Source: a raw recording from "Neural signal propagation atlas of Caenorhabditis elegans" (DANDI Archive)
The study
The authors activate single head neurons of immobilized, awake C. elegans with a cell-sized two-photon spot, usually about every 30 s, while imaging calcium across the head, to measure how activity passes between neurons and compare this with the anatomical wiring.

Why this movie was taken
It is one excerpt of many such recordings, not chosen for what it shows, and may be uneventful. The animal is a young adult, wild-type background (AML462), with nuclear GCaMP6s (brighter when calcium is higher) and the light-activated actuator GUR-3/PRDX-2 in its neurons. Left: fluorescence; small spots are neuronal nuclei, much larger blobs are probably not neurons. Right: dF/F against the first 7 s, orange up, blue down, saturating at ±100%, each frame averaged with the one before. A ring marks the laser's aim (59% from left, 47% from top of each panel) from 3 s before the pulse, red during it. The pulse, aimed at AVER, is at 7.3 to 7.8 s. Spinning-disk confocal, 2 volumes/s, 119 frames, 0 to 58.99 s. Each frame is a maximum projection of about 25 planes, so depth is lost. No motion or bleaching correction: movement gives paired orange and blue edges, and a flash only during the pulse can be laser artefact. Scale not recorded; the view may be rotated or mirrored.

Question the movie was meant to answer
Does calcium change in the targeted neuron or in other head neurons around and after the pulse, and if so where, when and in which direction?

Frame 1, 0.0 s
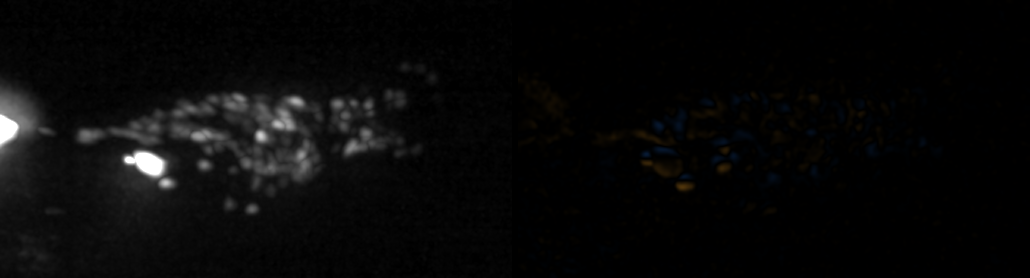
The head ganglia of this immobilized, awake worm form a crowded band of neuronal cell bodies, seen here as small GCaMP6s-labelled nuclei. From other work, these ganglia surround the nerve ring, where neurons signal through chemical synapses, gap junctions and released neuropeptides. The much brighter bodies beside and beyond the band are probably not neurons. Because the sensor sits in the nucleus, it reports somatic calcium somewhat smoothed and delayed, and resting brightness varies with expression as well as calcium.

The experiment will push on AVER, the right-hand AVE command interneuron, which in other work helps drive backward movement alongside AVA and AVD through the anterior motor neurons. Light acting on GUR-3/PRDX-2 should depolarize AVER and raise its calcium. Its partners might then rise, fall or stay silent, and spontaneous activity could mimic any of these.

For now the network is near its resting baseline: dF/F is faint and scattered across the ganglia, with no coherent group of neurons rising or falling. The strongest changes are adjacent increases and decreases around the large bright body and nearby isolated nuclei, the pattern expected from slight head movement rather than calcium. This frame also belongs to its own reference period, so only later departures will be informative.

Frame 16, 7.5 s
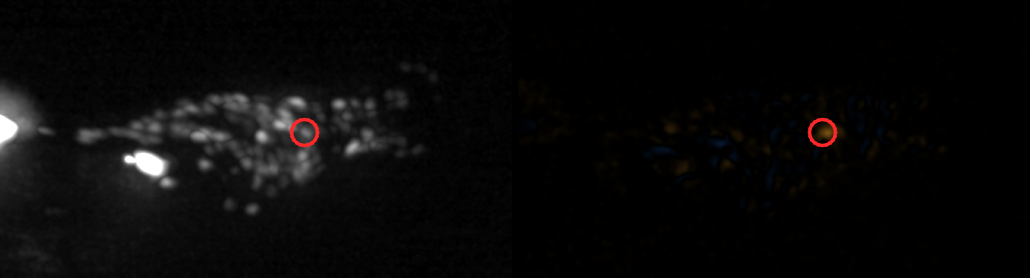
AVER's site brightens just as the light pulse begins. Until then its signal had held steady, so the rise does not continue an ongoing spontaneous transient. The increase is compact and rounded, with no matching decrease beside it, which argues against movement.

Light acting on GUR-3/PRDX-2 is probably starting to depolarize AVER and let calcium in. GUR-3 is a gustatory-receptor relative, and PRDX-2, a peroxiredoxin, is thought to link it to light-generated hydrogen peroxide. However, the pulse is still on and only a fraction of a second old, early for slow GCaMP6s in a nucleus, so some or all of this brightening could be two-photon excitation of the sensor itself. Only a signal that outlasts the pulse will establish a calcium response.

No other neuron shows a clear response yet. Before the pulse, the ganglia showed only brief, paired increases and decreases, mostly near the large bright body, consistent with slight head movement.

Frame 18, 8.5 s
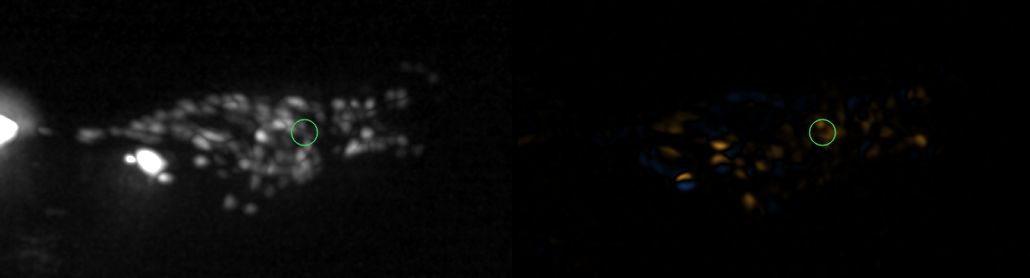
AVER shows no clear sustained calcium rise so far. Its nucleus is still about half again brighter than baseline at 8.0 s, just after the pulse, but by 8.5 s only a tenth or so remains and it has faded back among its dim neighbours. GCaMP6s usually decays over seconds, so this quick collapse suggests that much of the initial brightening was laser-excited sensor light. A calcium rise still building in the nucleus remains possible, because a slow nuclear sensor could lag the membrane by seconds.

Two neurons away from AVER are already brighter: an isolated cell at the edge of the ganglia is up by about half, and a distant cell across the gap from the main band has roughly doubled. Both remain dim, so they must persist before they count as responses.

Meanwhile the head tissue deforms: nuclei near the large bright body shift, while a bright nucleus in the middle of the ganglia barely moves. Head muscle or pharynx contraction could do this. AVE helps drive reversal, but one movement cannot be tied to the pulse. Most other new increases lie beside decreases and are mainly displacement.

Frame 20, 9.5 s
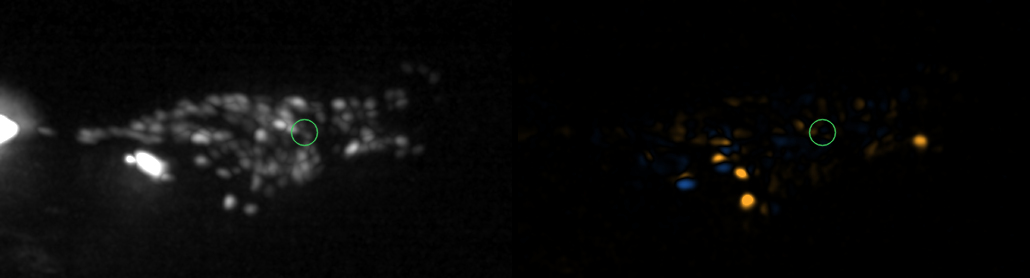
At least three neurons away from AVER are now gaining calcium together. One is an isolated cell at the edge of the ganglia, one a dimmer cell just inside that edge, and the third sits far off, across the gap from the main band. All three were raised at 8.5 s and climb through each volume: by 9.5 s the isolated nucleus is about four times its resting brightness and the distant one about three times, while the inner cell, previously lost in the background, now stands out clearly. They stay round, largely without a matching decrease, and the isolated cell's close neighbour barely changes, so displacement is a poor explanation.

AVER itself shows no sustained rise yet: its residue is gone, which strengthens the view that its flash was mostly laser light. The others begin within about a second of the pulse's end, so AVER could have recruited them, perhaps through a depolarization its nuclear sensor has not yet reported. Stray activation light or shared spontaneous activity, perhaps linked to the movement, fits equally well. Near the middle of the ganglia and the large bright body, paired changes still mostly report displacement.

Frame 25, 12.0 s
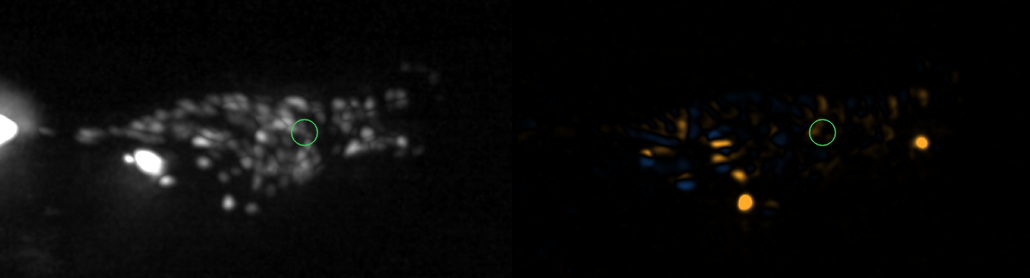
The isolated neuron at the ganglion's edge and the distant one across the gap are holding high calcium, at about four times their resting brightness, while the dimmer cell just inside the edge is already recovering. The head supplies a useful control: around 10.5 to 11.0 s it settles close to its baseline position and most paired changes fade, yet all three neurons stay raised. That strengthens the case for real calcium. The inner cell's nucleus dims through this same calm phase, losing roughly a third or more of its gain since 9.5 s, so its decline is probably calcium clearance after a brief depolarization rather than displacement.

Several seconds of elevation in the other two suggests prolonged depolarization, common in the graded neurons of worms, although slow GCaMP6s clearance probably extends it. Renewed head movement at 11.5 s brings back paired changes through the ganglia.

AVER's nucleus is starting to brighten: it lies within a few per cent of baseline at 10.5 s but about a quarter above it by 12.0 s. The gain is small and lies toward one side of the laser's aim, so a late target response and a bordering cell are both possible.

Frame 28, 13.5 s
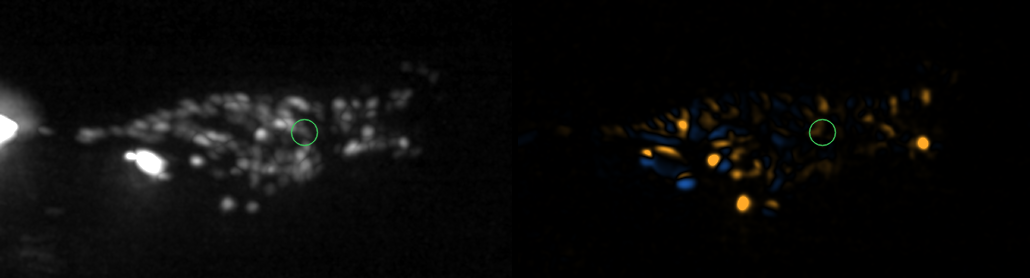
The neurons that rose first are now separating. The distant neuron still holds high calcium nearly six seconds after the pulse, but the isolated cell has begun to recover: it stays about four times its resting brightness through 13.0 s, then falls clearly by 13.5 s, though movement may contribute. The inner cell keeps fading. As the head briefly settles at 12.5 s, a second neuron appears about one cell width deeper into the ganglion, at a nucleus that was dim before the pulse, and it brightens by about half. Both nuclei are visible at once, so this is a new cell rather than a revival of the first.

A nucleus between the large bright body and the ganglion brightens from about 11 to 13 s, reaching display saturation by 13.5 s. It has also shifted, leaving a decrease behind, but its own peak brightness nearly doubles at 13.5 s, which displacement within the plane would not produce. This is possibly a new calcium rise, late enough to suggest an indirect route or spontaneous activity.

AVER's nucleus remains about a quarter to a third above baseline, including at 12.5 s when the head is calm, which favours a slow calcium rise over movement.

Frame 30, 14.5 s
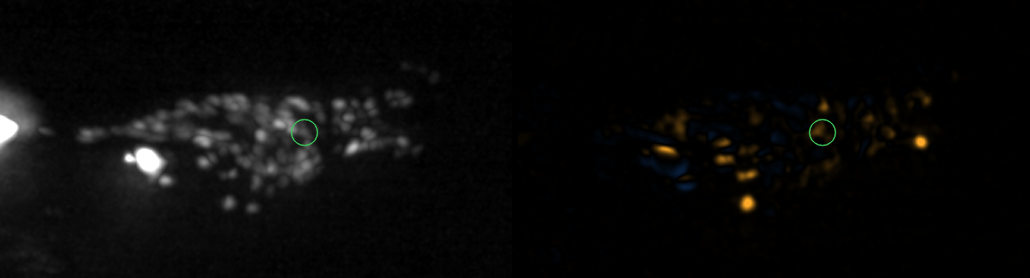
The isolated and distant neurons remain raised as the head settles closer to baseline, again separating their prolonged response from displacement, but both are now recovering. By 14.5 s the isolated cell's gain has fallen to roughly half its peak or less, about seven seconds after the pulse. A gradual decline would fit weakening depolarization, with calcium being pumped out and GCaMP6s slowly unbinding it. Just inside the edge, two adjoining neurons change in opposite directions: the first recruit has lost most of its gain, while its neighbour has doubled from its resting brightness.

The possible late recruit between the large bright body and the ganglion loses much of its dF/F gain as it moves back. Yet at 14.0 s, almost in its original place, the nucleus is still about half again as bright as before the pulse. Displacement within the plane cannot account for that, so a calcium rise remains the better reading, although a change in depth is not excluded.

AVER's nucleus is about 45% above baseline at 14.0 s while paired changes around it fade. This supports a delayed calcium rise in the target or in a cell touching it.

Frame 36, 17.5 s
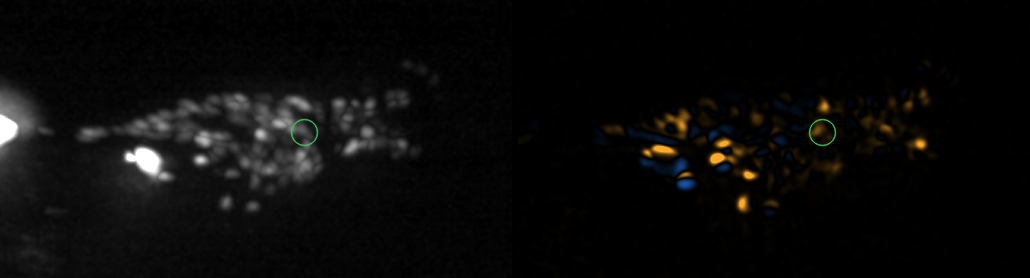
The first recruits are recovering while later neurons gain calcium. At about 16 s the head settles and most paired changes fade, yet the isolated neuron stays at more than twice its resting brightness; by 17.5 s it has lost over half of its peak gain. The distant neuron weakens through 16.5 s and only partly rebounds, consistent with calcium clearance without a smooth decline. Just inside the edge, the first recruit disappears into the background, and its neighbour stays at two to nearly three times its resting level.

The nucleus on the ganglion's edge facing the large bright body strengthens from 15.0 s and stays raised through the quiet phase, with its own brightness more than doubled. Its delay suits polysynaptic or peptide signalling, or spontaneous activity.

A nucleus beside the large bright body darkens persistently, but a thin gain along one side suggests displacement rather than inhibition.

AVER's nucleus reaches about one and a half times baseline, and remains raised while the head is calm; most ganglion nuclei change by only a few per cent. The gain is centred slightly off the flash, so it is probably AVER or the cell touching it.

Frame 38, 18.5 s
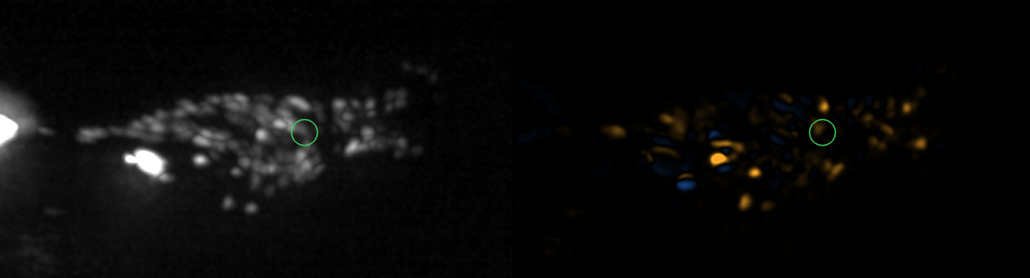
The isolated neuron continues to recover, about ten seconds after the pulse ended, and now holds less than twice its resting brightness. Its gain keeps shrinking even as the head settles and the paired changes around the large bright body fade, so displacement alone is an unlikely cause. Calcium is probably being pumped out as depolarization wanes. The distant neuron also weakens, to about twice its resting level. Just inside the ganglion's edge, the signal now comes only from the second, later neuron, which is compact and raised to two or three times its resting level. Its late start and sustained rise show that these cells do not simply follow one shared signal.

The late candidate facing the large bright body stays saturated throughout, far exceeding the weak decreases beside it, and its nucleus is more than twice as bright as at rest. Outlasting this calmer phase strengthens the case for a real calcium rise, though a change in depth could contribute.

AVER's nucleus eases slightly but remains about a quarter above baseline with the head calm, so its slow rise persists.

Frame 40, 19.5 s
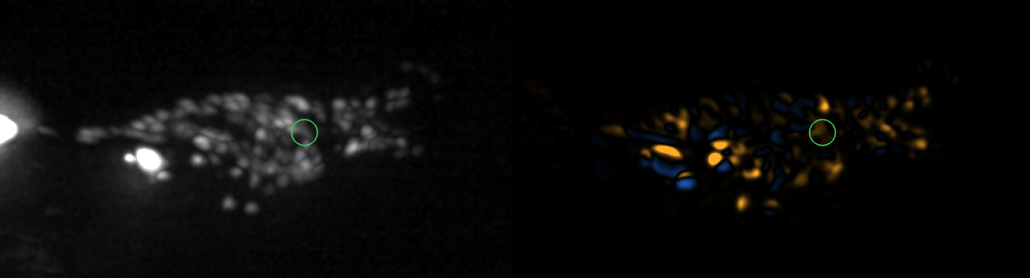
The head deforms again, so most of the new signal comes from displacement rather than synchronized neuronal activity. The large bright body gains along one side and loses along the other, while paired changes return through the ganglia. Even the isolated neuron and its close neighbour briefly separate at 19.0 s before nearly regaining their spacing, suggesting uneven tissue strain, perhaps from head-muscle or pharyngeal contraction.

The late candidate facing the large bright body reaches about two and a half times its resting brightness at 19.0 s but is visibly dimmer by 19.5 s. Its dF/F still saturates, partly because of averaging with the preceding volume. Calcium clearance is possible, but one sudden drop during movement could also be a depth shift.

The isolated neuron's fall has paused at a moderate, narrower gain, and the distant neuron likewise stays raised. The later neuron just inside the edge remains raised, though the strain displaces it and smears its signal at 19.0 s. A further nucleus, on the ganglion's edge side some way from AVER, has brightened over the last second and nears twice its resting level.

AVER's nucleus stays a third to almost a half above baseline, a sustained elevation rather than a brief flicker.

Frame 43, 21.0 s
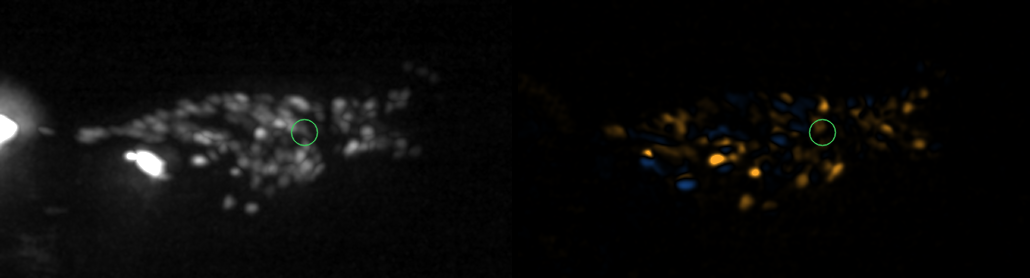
The active neurons are diverging as the head settles. The later neuron just inside the ganglion's edge sharpens into a compact, near-saturated gain by 20.0 s and keeps it through 21.0 s, at about three times its resting brightness, while paired changes around the large bright body fade. Its calcium therefore probably remains high more than 13 s after the pulse. The isolated neuron has only a moderate gain and the distant one weakens slightly further, consistent with calcium clearance. Such different time courses suggest cell-specific drive or clearance, though I cannot separate these. The newly raised nucleus on the edge side, some way from AVER, holds about twice its resting level.

The late candidate stays saturated, and its nucleus, dim at 20.0 s, brightens again by 20.5 s. A shift in position or depth explains that dip better than clearance.

The nucleus beside the large bright body reappears at 20.5 s and then merges with it again, so its persistent decrease still fits displacement better than inhibition. AVER's nucleus falls unevenly to about a fifth above baseline, probably the start of its recovery.

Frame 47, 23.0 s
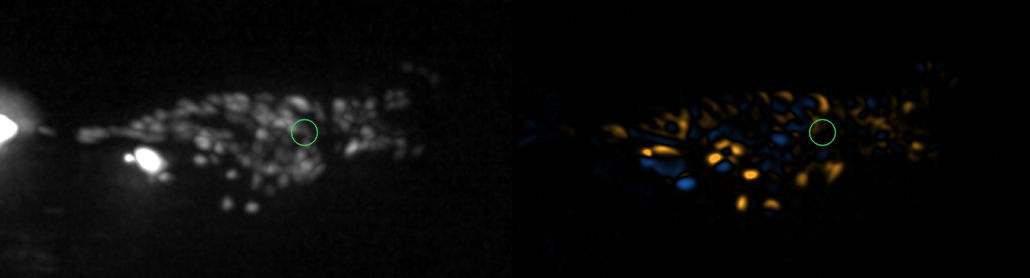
The first recruits' calcium keeps clearing while the head is calm, until movement returns. Through 22.0 s the isolated neuron fades to a weak gain, extending its recovery to more than 14 s after the pulse. At 22.5 s it brightens again, narrow and shifted, as its spacing from its close neighbour widens, the neighbour brightens in parallel, and the large bright body develops opposed increases and decreases. This shared brightening makes tissue strain or a depth shift the likelier explanation, though a small second rise is possible. The distant neuron weakens further but remains above rest.

The later neuron just inside the edge stays saturated, at about three times its resting brightness, probably still holding high calcium. The nucleus on the edge side, some way from AVER, also holds about twice its resting level. The late candidate's nucleus dims from 22.5 s and its raised area shrinks by 23.0 s while the adjoining decrease grows. Its similar dip near 20 s reversed, so I favour displacement over calcium clearance for now.

AVER's nucleus drops to about a tenth above baseline during the movement, which may be continued recovery or displacement.

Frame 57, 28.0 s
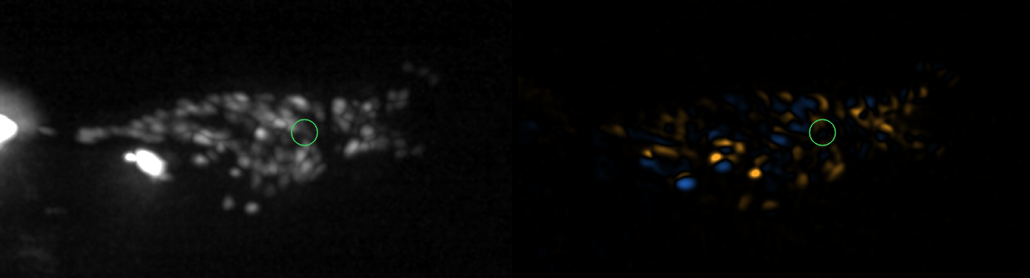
The isolated neuron has nearly returned to resting calcium about 20 s after the pulse. The rebound from 22.5 s falls away over these five seconds, despite fluctuations, to a faint gain like that of its close neighbour. That supports tissue strain over a second activation, with calcium clearance resuming underneath.

The later neuron just inside the ganglion's edge behaves differently. It stays saturated through every shift of the head, at two and a half to three and a half times its resting brightness. Prolonged depolarization or slower clearance could sustain this, but a lasting depth change is not excluded.

The late candidate's own brightness is falling: its nucleus, more than twice as bright as at rest at its peak, is back near its starting level by about 27 to 28 s. The calcium rise has therefore probably ended. Its dF/F still saturates in a shrunken area because the nucleus now sits slightly away from its starting place, with stable gains and decreases alternating around it.

The distant neuron no longer stands out from its neighbours. AVER's nucleus, still about a quarter above baseline at 23.5 s, returns to it by 28.0 s, which ends its slow rise.

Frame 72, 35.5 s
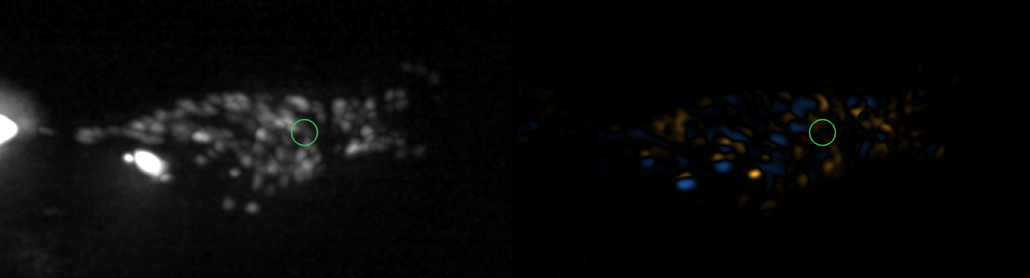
The late candidate facing the large bright body stays quiet: its nucleus has fallen below its resting brightness, so the modest gain that remains beside it reports its changed position rather than calcium. Head movement provides a control: the large bright body develops strong opposed edges around 29.0 and 33.0 s and nearly loses them at 30.5 and 35.5 s, yet the candidate fades in both postures. Lower calcium than before the pulse is possible, but a slow depth shift of this nucleus explains the dimming as well.

The later neuron just inside the edge remains strongly raised about 28 s after the pulse, with its nucleus starting to dim from about 34 s, perhaps the first sign of recovery. The isolated neuron falls close to baseline. The nucleus on the edge side, some way from AVER, loses part of its gain. The nucleus beside the large bright body keeps an unchanged decrease, more like a lasting shift than evolving inhibition.

AVER's nucleus stays at baseline, so its earlier rise has not recurred, and no new neuron clearly joins. What drove the others remains unresolved.

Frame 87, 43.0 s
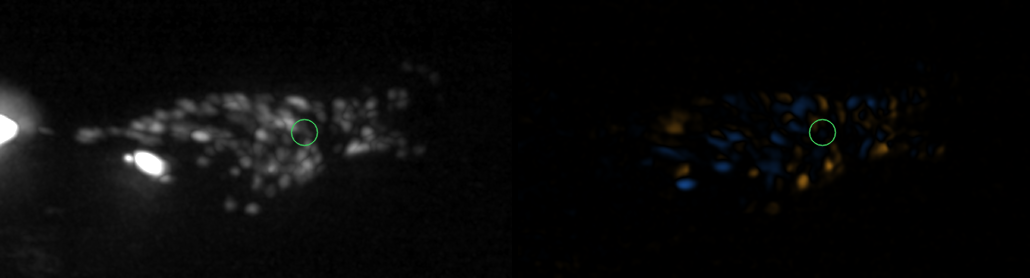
The later neuron just inside the ganglion's edge is now recovering. Its gain falls from near saturation to weak by 43.0 s, about 35 s after the pulse, with only a small rebound near 40.5 s. The large bright body shows little edge change, so calcium clearance after waning depolarization is the likeliest cause, though slow depth drift could contribute. The late candidate facing that body has lost its gain while its adjoining decrease remains, as expected if a calcium transient had overlain a lasting shift.

Two spots on the ganglion's edge side, a short way from AVER, strengthen from about 38.0 s. They are compact and mostly unpaired, so they may be neurons gaining calcium. For the one nearer the edge this is a second rise: it doubled from about 19.5 to 23.5 s, partly subsided by 36.5 s, and now climbs past that level. Repeated slow rises some 10 to 35 s after the pulse more probably reflect spontaneous activity or drift than a direct response.

The nucleus beside the large bright body keeps its decrease while the adjoining gain grows, again favouring displacement over inhibition. The isolated neuron stays near baseline, and AVER shows no new rise.

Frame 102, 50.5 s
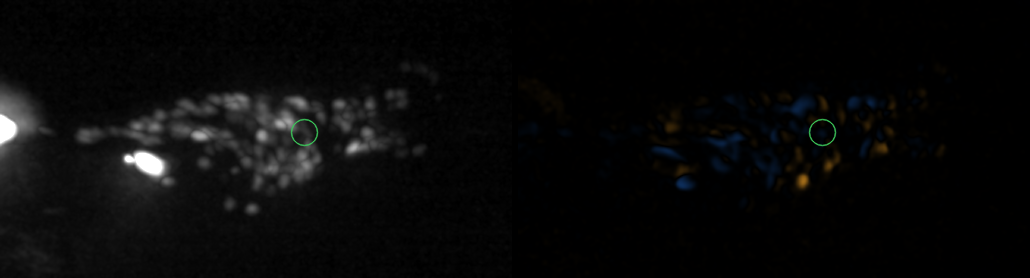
The later neuron just inside the edge finishes its recovery: its gain fades from weak to almost nothing by 50.5 s, and its nucleus is dimmer than at 43.0 s. The head is briefly displaced near 45.5 s, when the large bright body and a central nucleus shift together, but both are nearly back by 47.0 s, while the cell keeps fading. Continued calcium clearance is therefore likelier than that movement, though depth drift could contribute; bleaching is a poor explanation because most ganglion nuclei keep their starting brightness. The isolated neuron also loses its last faint gain, so both neurons are back near rest.

Of the two late spots near AVER, the one nearer the ganglion's edge stays compact and strongly raised through the movement and after it, at more than twice its resting brightness, while the other fluctuates without a clear trend. The first remains a candidate for slow, spontaneous calcium elevation, but lasting drift is not excluded.

The persistent decrease beside the large bright body is unchanged. AVER's site is slightly below its pre-pulse level, which a small shift in position or depth could explain better than delayed inhibition.

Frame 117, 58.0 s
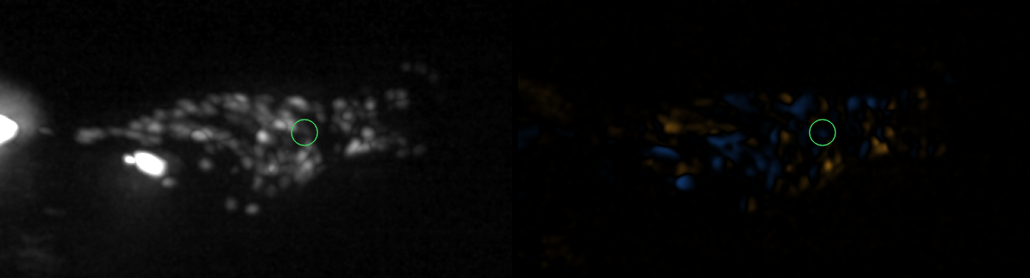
The two late candidates near AVER part ways. The neuron nearer the ganglion's edge loses most of its gain between 50.5 and 53.0 s and stays weak, ending its sustained elevation. Its neighbour strengthens to a peak around 53.5 to 54.0 s, about half again its resting brightness, then falls unevenly to a moderate gain. The large bright body barely moves and no strong decrease opens beside either cell, so separate spontaneous calcium transients are possible. Their near-exchange could equally reflect a local shift in depth, and the second cell's fluctuations favour caution.

The early recruits show no second activation: the isolated neuron has only faint paired edges and the later inner neuron also remains at rest. The decrease beside the large bright body persists with a variable adjoining gain, still suggesting displacement.

AVER's site stays slightly below its starting level. Overall, several neurons probably had calcium rises after the pulse, and the target's own nucleus probably rose slowly between about 11 and 28 s. Because several of the others rose before that nuclear signal, and there is only one pulse, I cannot assign them to AVER's activation.

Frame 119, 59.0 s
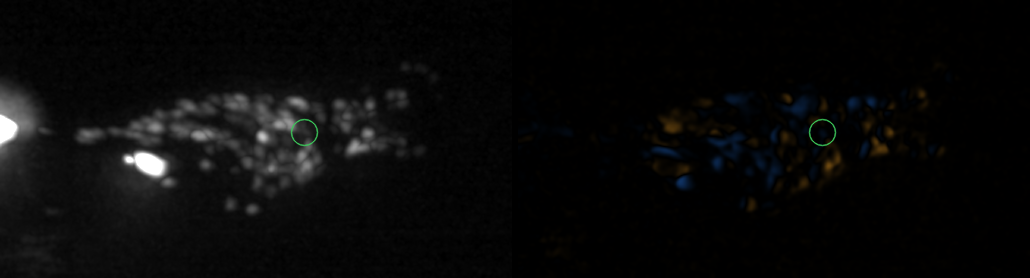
The network ends the recording near a steady state, with no neuron visibly starting or finishing a calcium transient in this last second. The moderate gain a short way from AVER, toward the ganglion's edge, persists with only small fluctuations, so it does not show whether that neuron is still recovering or has shifted slightly in depth. The isolated neuron keeps only faint paired edges, and the inner neurons stay at rest, so none of the early or later responders shows a second activation. The decrease beside the large bright body is also unchanged, still fitting a lasting displacement better than inhibition.

AVER's site remains slightly below its pre-pulse level some 51 s after the pulse, so its slow rise has not recurred. The early rises in the isolated and distant neurons remain the best evidence of neuronal activity here, and the delayed brightening within the laser's aim is the best candidate for the target's own response. Whether AVER drove the others would need repeated pulses, motion correction and identified neurons.

